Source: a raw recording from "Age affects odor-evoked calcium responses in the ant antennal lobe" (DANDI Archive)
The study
The authors image odour-evoked calcium signals in the antennal lobe of living clonal raider ants (Ooceraea biroi) and ask whether odour coding differs between young, nurse-like adults (about two weeks old) and older, forager-like adults (about two months old).

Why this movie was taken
It is one of many recordings, across ants of both ages, with five general odorants, two alarm pheromones or paraffin oil solvent. Here a 61-day-old worker gets 48% propionic acid, a general odorant, triggered from 2.4 to 7.4 s. GCaMP6s in Orco-positive olfactory sensory neurons reports calcium in their axons in the glomeruli. Right antennal lobe; up is lateral, right is anterior, though the picture may be rotated or mirrored. Top row: mean of 4 planes 25-70 µm deep; bottom row: 4 planes 85-130 µm deep. Left: fluorescence, contrast set separately for each row. Right: dF/F against the first 3 volumes (dark grey none, brighter a rise, black a fall). Two-photon, 40 volumes 1.21 s apart, 0-47.18 s; 0.385 µm per pixel. Only 8 of 33 planes are used, so some glomeruli are missed. Planes were rigidly aligned in x and y; depth movement remains and can cause flicker or mottling, and bleaching can cause slow dimming.

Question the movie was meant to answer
Does calcium in this older ant's antennal lobe change around the odour stimulus, and if so where and when?

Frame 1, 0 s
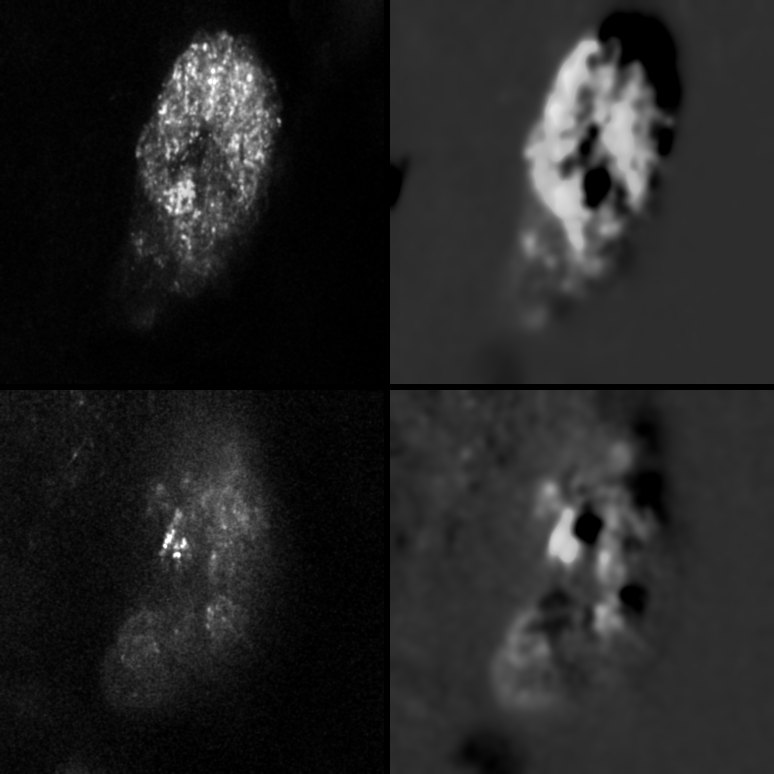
The olfactory sensory neurons of this forager-age ant send axons from the antenna into the antennal lobe, where their terminals form glomeruli, the relay sites onto projection neurons and local interneurons. In ants generally, each glomerulus collects neurons sharing receptor expression, so an odour is encoded by which glomeruli become active. Odorant receptors work with Orco as cation channels; depolarisation drives spikes, and calcium entering the axons brightens GCaMP6s. The propionic acid pulse will test which terminals respond, and for how long. Acids are often sensed through Orco-independent ionotropic receptors in other insects, so part of the response may be invisible here.

The lobe is now in its pre-odour state. Axon terminals pack the superficial lobe with speckled resting fluorescence, including one compact brighter cluster; the deeper lobe is dimmer, with a few intense terminals and faint, rounded glomerular outlines. Those differences could reflect axon density, GCaMP expression, resting calcium or imaging depth. The strong apparent rises already present cannot be odour-evoked: they lie beside matching falls along the lobe's edge and next to the bright deep terminals, as expected if the brain shifted between this volume and the other two baseline volumes. Spontaneous activity could contribute, but cannot be separated from that movement yet.

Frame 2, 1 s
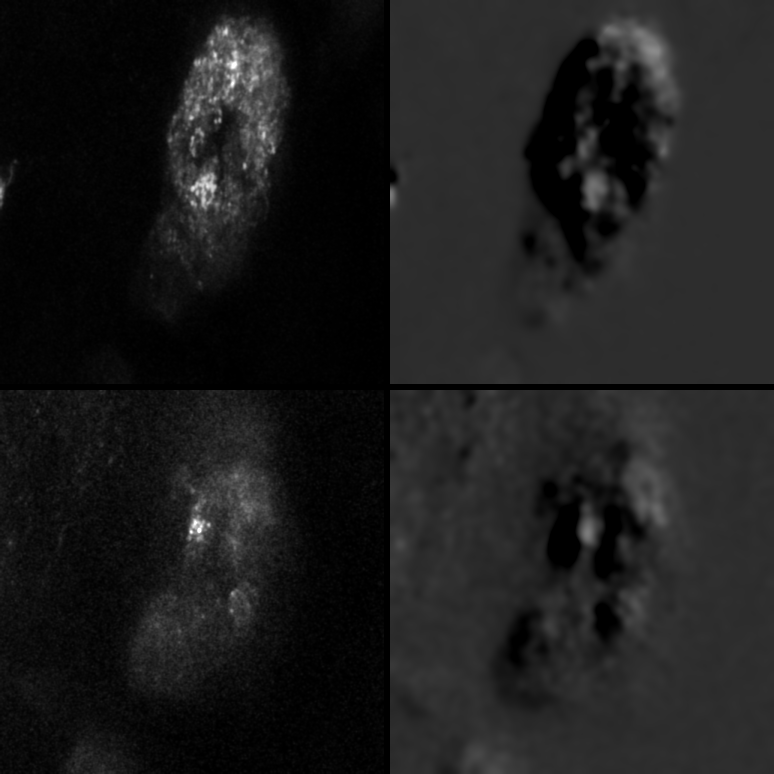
The antennal lobe has moved within the head, and its sensory axons show no convincing calcium change; propionic acid is still about a second away. The whole lobe and its bright superficial cluster shift together toward one side, and dF/F flips sign: the posterior flank and much of the interior that appeared to rise now appear to fall, while the opposite edge brightens. Real activity would not reverse across both depths along the lobe's outline, so this strengthens the movement explanation.

The tissue probably also moved in depth. Small ring-like terminal outlines emerge beside the dim superficial centre, while the deep intense terminals become more compact and the rounded outlines near the lower end fade. Rings fit axons ending around a glomerulus's rim, as in honeybees. Muscle contraction or gut and haemolymph movement in this living ant could be the cause. Because the baseline blends these positions, an odour response must be judged by brightening within an identifiable glomerulus.

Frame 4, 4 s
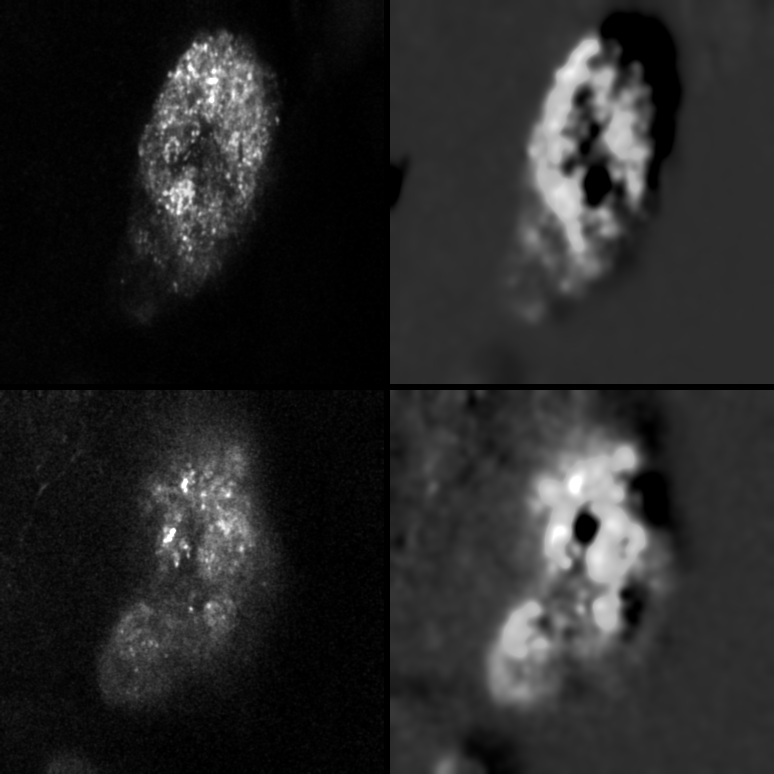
The propionic acid pulse has begun, but the antennal lobe has also jumped about 9 µm back posteriorly and medially, so this first volume after onset mixes any odour response with movement. Nothing convincing appeared in the volume taken as the valve was triggered. Now the whole lobe is displaced: the superficial cluster and the small ring-like glomerulus in the deep lobe shift by similar amounts, and the anterior margin turns to an apparent fall while the posterior flank appears to rise. The cluster's own dark patch marks the place it left, not silenced axons.

Sliding sideways explains less of the deep lobe. Several intense terminals now light up in its lateral half, where there was mostly one compact group, and the speckled region anterior to them brightens. Sensory axons there may be filling with calcium as odour-driven spikes arrive. However, a depth shift bringing brighter terminals into these planes would look similar, and the rounded outlines reappearing near the medial end favour some depth change. Persistence alone will not separate the two, because a lobe resting at a new depth would also stay bright; a comparison between matching positions is needed.

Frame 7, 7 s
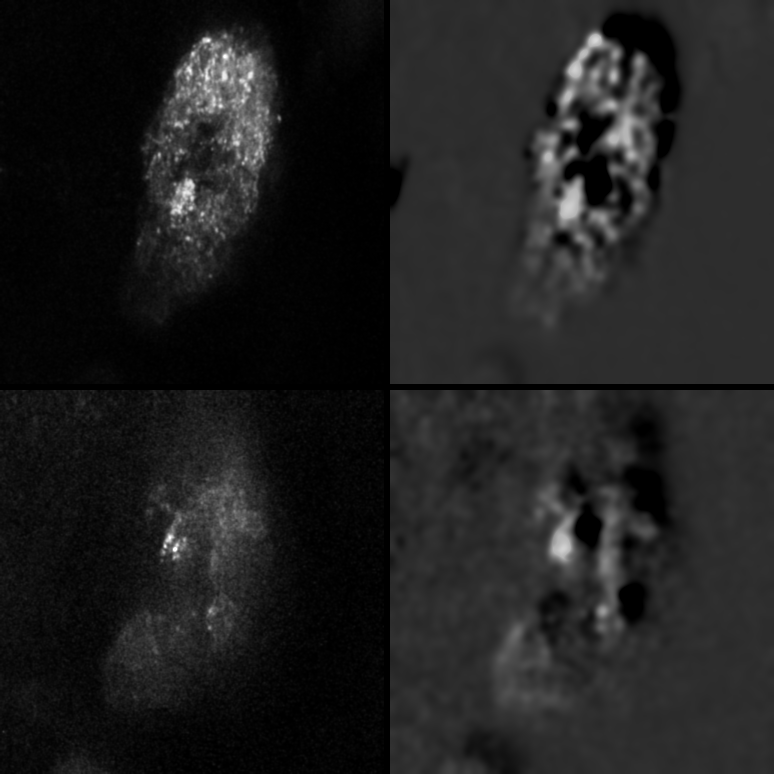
The deep lobe's apparent response holds through most of the propionic acid pulse, then collapses within one volume, probably because the brain moved in depth. At 5-6 s the intense lateral terminals and the rounded medial glomeruli stay bright in nearly the same pattern, and the lateral group strengthens slightly. That would suit sensory axons firing throughout the odour, but also a lobe settling at a different depth.

The drop comes around valve closure, yet looks too abrupt and widespread for odour offset alone: spikes can stop quickly, but GCaMP6s usually releases calcium over a second or more. Anatomy changes with it. The lateral terminals and medial outlines fade, small superficial rings disappear, and the superficial cluster becomes compact, while one deep posterior terminal group remains intense. The deep lobe now looks almost exactly as it did at 0 s, just before the first anterior swing, so the pre-odour state is reproduced in brightness and anatomy together. A smaller odour response could be hidden within this movement, but none can be assigned securely to a glomerulus.

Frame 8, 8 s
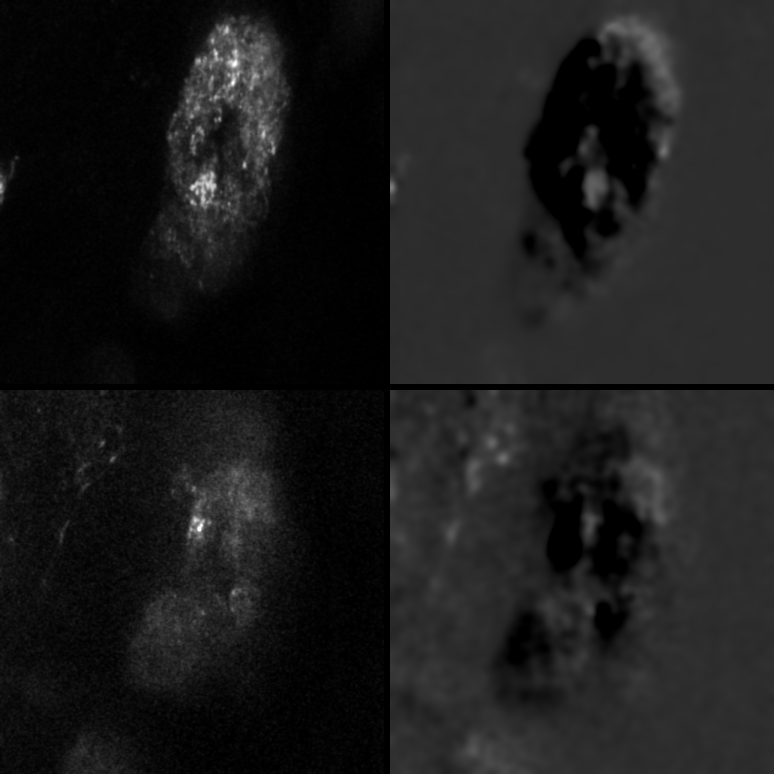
The antennal lobe has swung anteriorly again just after the propionic acid valve closed, and its sensory terminals show no calcium rise beyond what they had in this position before odour. The superficial cluster, the deep intense terminals and the small ring-like glomerulus keep their arrangement and move together by about 9-10 µm, anteriorly and slightly laterally. Most of the superficial lobe now reads as a fall, with a rise along its leading edge, but its terminals remain visibly bright, so this is not evidence that axons were silenced or inhibited after the odour.

Small outlines reappear beside the dim superficial centre, and the posterior flank darkens as it did at 1 s. The lobe has probably returned near that earlier position, which suggests a repeated body movement and allows a like-for-like comparison: aligned with the 1-2 s volumes, the deep lobe averages about a tenth dimmer, not brighter. A strong response, still decaying, should have shown here, although a small one could be masked by depth. Posterior to the deep lobe, a thread faintly visible at 0 s and 4-6 s brightens into fine branched processes. They probably came closer to focus and could be neurites or autofluorescent tracheae.

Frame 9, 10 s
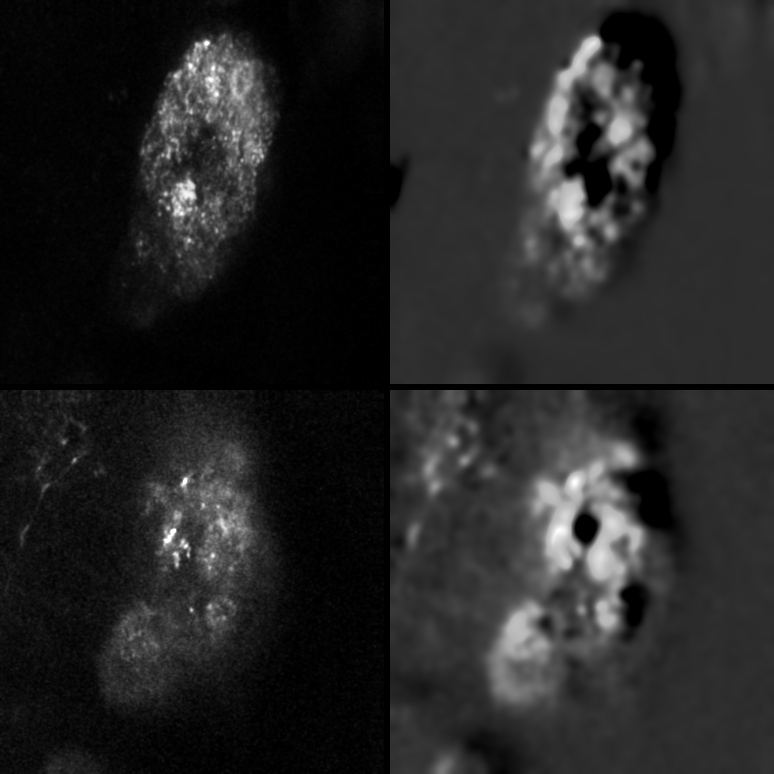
The antennal lobe has swung back posteriorly and slightly medially, and the deep pattern seen during propionic acid returns more than two seconds after the valve closed. The bright superficial cluster and the small ring-like glomerulus shift together by nearly the same amount. The compact deep terminal group again resolves into several intense spots, the speckled region anterior to it sharpens, and the rounded medial glomeruli regain their texture. This recurrence further weakens the odour interpretation at 4-6 s, because the same sensory terminals brighten again as the lobe returns. Sideways position alone is not enough, since at 0 and 7 s the lobe was still posterior while its deep terminals were dim.

Lingering odour or a rebound in axonal calcium could contribute, but neither readily explains why quite separate glomeruli fade and recover in step with displacement. More likely, a body movement is swinging the brain between two positions and depths. The fine posterior processes also shift posteriorly and brighten further, so they are probably attached to the brain, although their identity is still uncertain.

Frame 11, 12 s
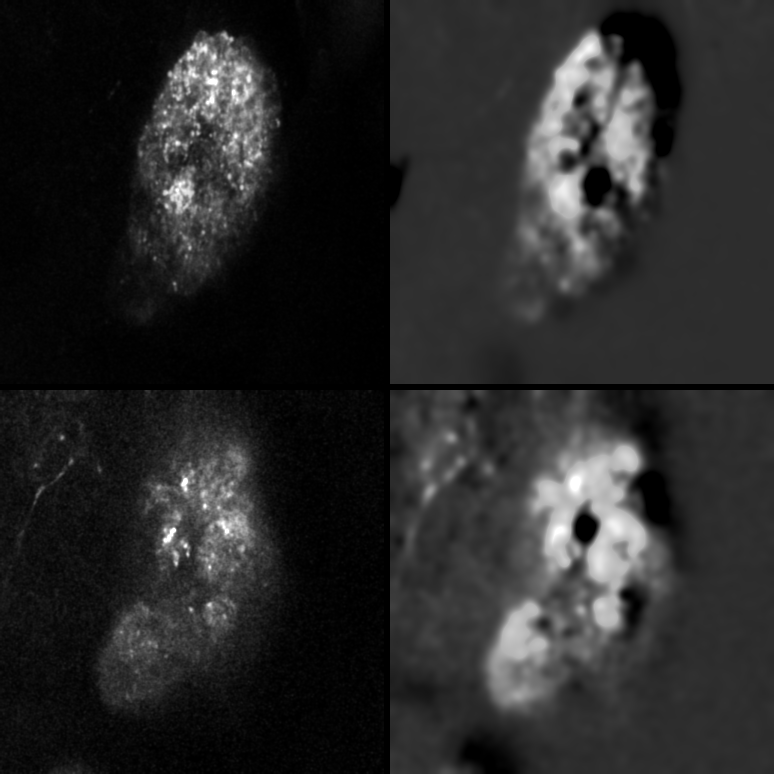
The antennal lobe settles near its posterior position, yet its sensory terminals keep brightening gradually, about four to five seconds after the propionic acid valve closed. In the superficial lobe the brightening spreads along both flanks and through the lateral half, while the compact cluster hardly brightens and looks less concentrated. In the deep lobe the speckled anterior glomeruli and the far lateral ones strengthen, whereas the intense posterior terminals and the small ring-like glomerulus change little in shape.

With so little sideways shift, displacement alone no longer explains this. Late or lingering calcium in some axons is possible, but a slow depth drift is more likely. The posterior branched processes lose side branches as one thread becomes longer and more continuous, and a fine line appears beside the superficial lobe, as if different tissue is entering the planes. My two-position description was therefore too simple: the brain also seems to drift within a position.

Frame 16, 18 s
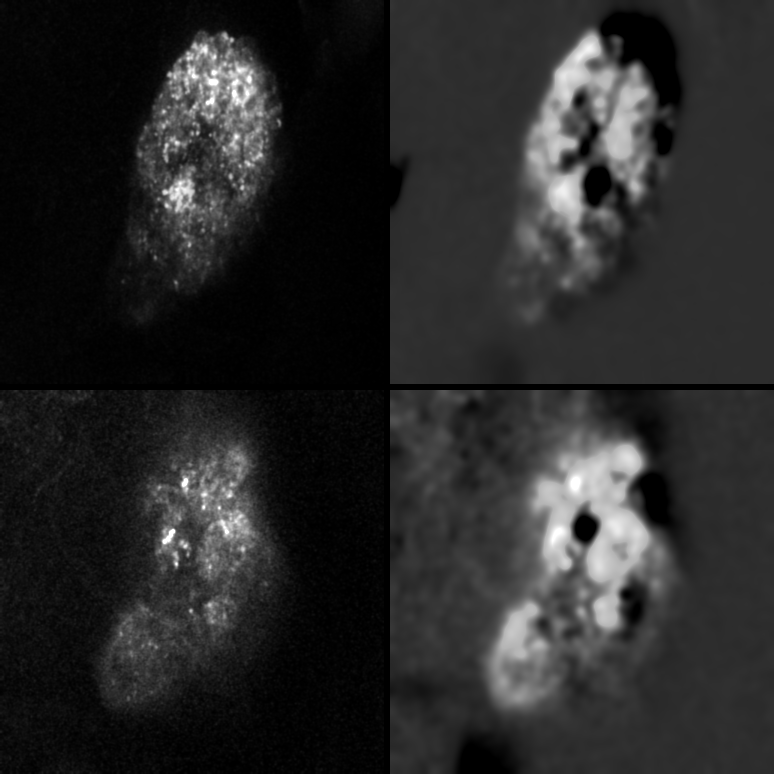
The antennal lobe now rests almost still from side to side, and most of its sensory terminals hold a steady fluorescence until nearly 11 s after the propionic acid valve closed. A lingering odour response should decline as axons clear calcium and GCaMP6s releases it, so this plateau more likely reflects a lobe lying in a different position from its baseline.

Slow depth drift probably continues beneath that stability. The fine posterior processes fade stepwise to a faint thread by 16-18 s, while the neighbouring intense terminals barely change. The lateral deep terminals dim by about a tenth after 13 s, partly recovering by 18 s, and a far lateral glomerulus gains a darker centre; a small ring also sharpens in the lateral superficial lobe. The small deep glomerulus and the rounded medial group of glomeruli keep nearly constant brightness. Slightly different slices through the lobe would explain such local changes, although local falls in axonal calcium could contribute. No delayed odour response can be assigned securely.

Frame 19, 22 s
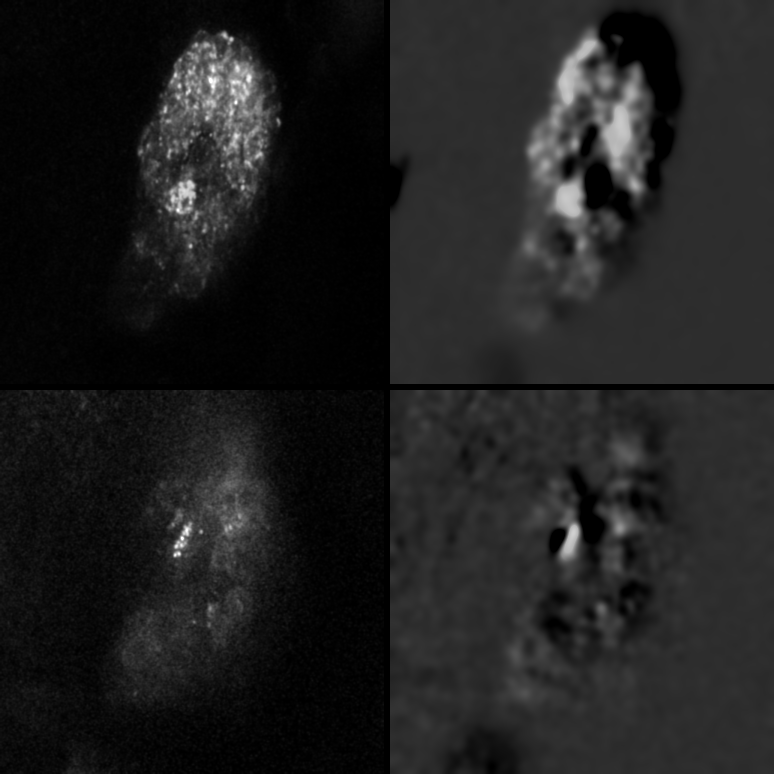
The antennal lobe probably begins another abrupt movement about 14 s after the propionic acid valve closed. Its deep terminals hold their raised fluorescence until 21 s, brightening slightly in the lateral half, then the whole deep pattern falls close to baseline within one volume. Speckled lateral glomeruli and the rounded medial outlines vanish together. One intense posterior group survives as a row of beads, and the small ring-like glomerulus becomes two separated streaks, one near its old position and one displaced anteriorly. They are probably the same terminals caught at successive positions in the averaged planes. The superficial lobe dims only in part; its cluster becomes compact and barely moves sideways.

This closely repeats the 7 s collapse with no odour change to cause it, strengthening the movement reading of that event. A simultaneous calcium fall across separate glomeruli would be unlikely to double one of them or erase the anatomy of others. If the planes are scanned from the surface downward, the brain started moving partway through this volume, which would explain why the deep lobe is displaced first.

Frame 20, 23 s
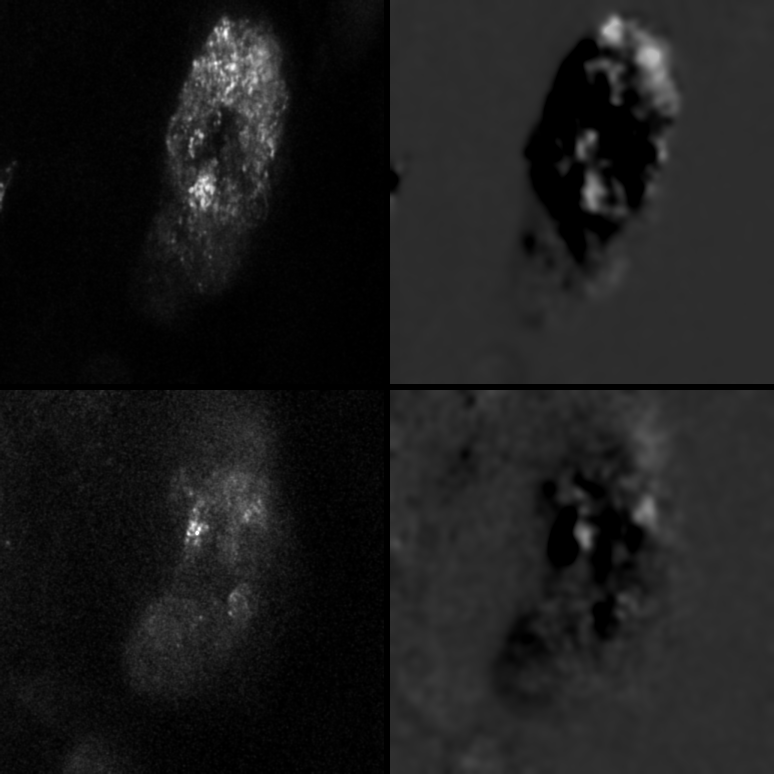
The antennal lobe completes an anterior and slightly lateral swing almost 16 s after the propionic acid valve closed, with no calcium change in its sensory axons that can be separated from it. The superficial cluster and deep terminals move together, most of the superficial lobe turns to an apparent fall, and only its anterior-lateral rim and displaced bright patches rise. The terminals themselves remain fluorescent, so they have not been silenced.

The deep row of beads gathers back into a compact group, while the doubled small glomerulus becomes one ring and the rounded medial group of glomeruli regains its outline. The 22 s volume was therefore probably caught in mid-movement, at the start of this swing. A deep collapse followed one volume later by an anterior swing repeats the 7-8 s sequence, and small patches again appear beside the dim superficial centre. A recurring body movement fits best.

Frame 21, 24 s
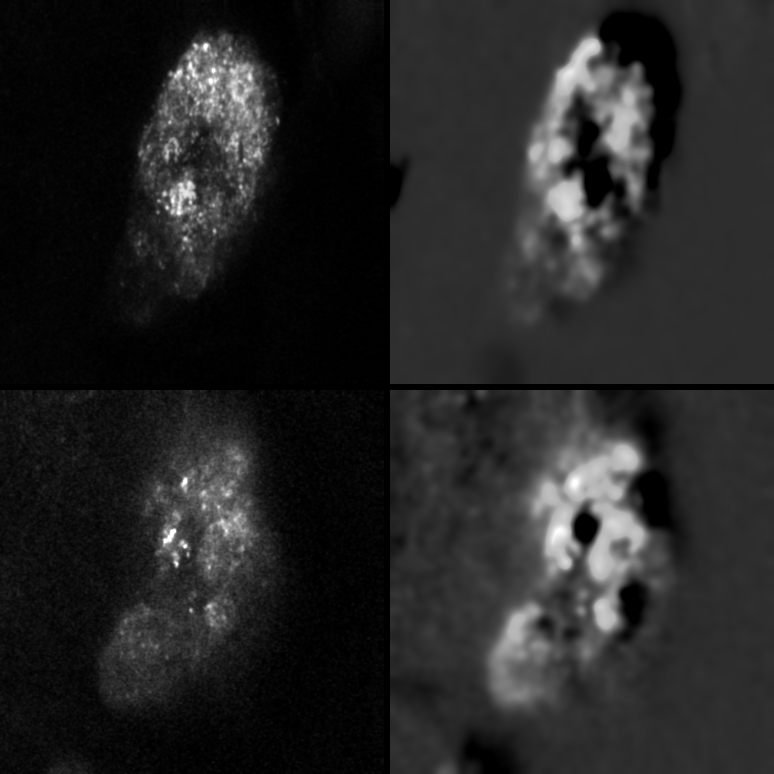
The antennal lobe swings straight back to its posterior, slightly medial position, and its sensory terminals brighten again almost 17 s after the propionic acid valve closed. The superficial cluster, the intense deep terminals and the small ring-like glomerulus all shift by nearly the same distance, leaving dark patches where they had been. The deep posterior group splits into several spots again, the speckled anterior and lateral glomeruli reappear, and the rounded medial group of glomeruli regains texture.

This completes the same sequence as at 7-10 s: deep collapse, brief anterior swing, then return with brightening, each step one volume apart. The opening four seconds probably followed it too, with a dim deep lobe at 0 s, a longer swing at 1-2 s and a return at 4 s. With no odour pulse this time, it acts as an internal control, showing that movement alone can produce a brightening like that at 4 s. Nearly every visible glomerulus rises, whereas odours usually recruit a subset. The driver is probably an intermittent muscle contraction, perhaps gut pumping, since the insect oesophagus passes through the brain. Some calcium change could still be hidden within it.

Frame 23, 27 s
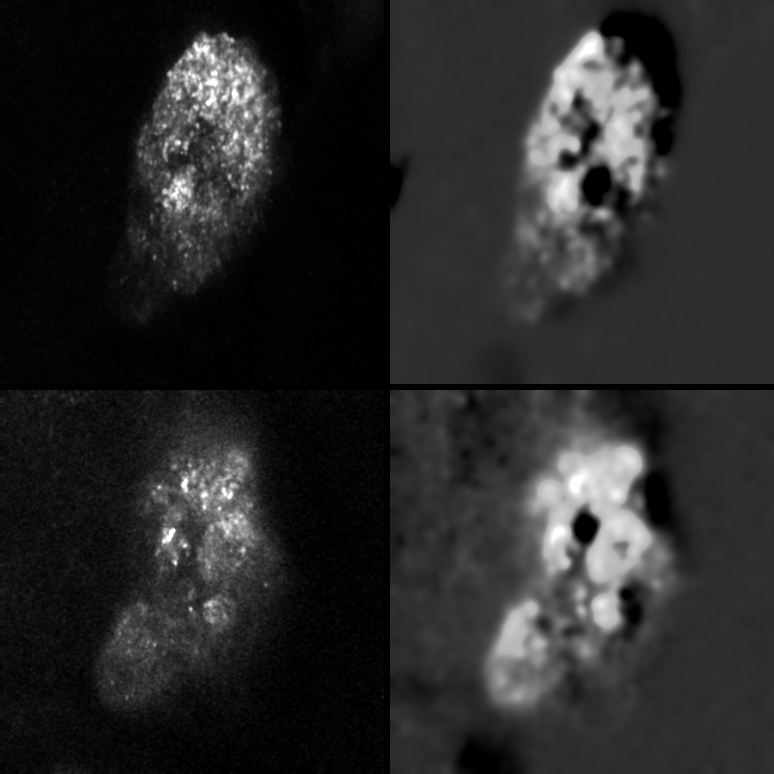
The antennal lobe relaxes after its swing, and most of its sensory terminals brighten stepwise over two volumes, about 19 s after the propionic acid valve closed. Superficially, the brightening fills both flanks and the lateral half, while the compact cluster becomes more diffuse and the small outlines beside the dim centre lose definition. In the deep lobe the lateral and anterior speckled terminals and the small glomerulus strengthen, yet the intense posterior terminals barely change.

The same regions brightened in the same order after the earlier swing, at 10-12 s, and also from 4 to 6 s during the odour. Repetition without odour makes late or lingering axonal calcium a poor explanation for the 10-12 s rise, and makes the slight strengthening at 5-6 s weak evidence for a response. More likely, the brain snaps back quickly and then settles slowly in depth, as soft tissue does after a muscle contraction, bringing denser terminals into the planes. Sideways shift is now slight, so it contributes little. Spontaneous calcium activity remains possible but would have to mimic the earlier sequence closely.

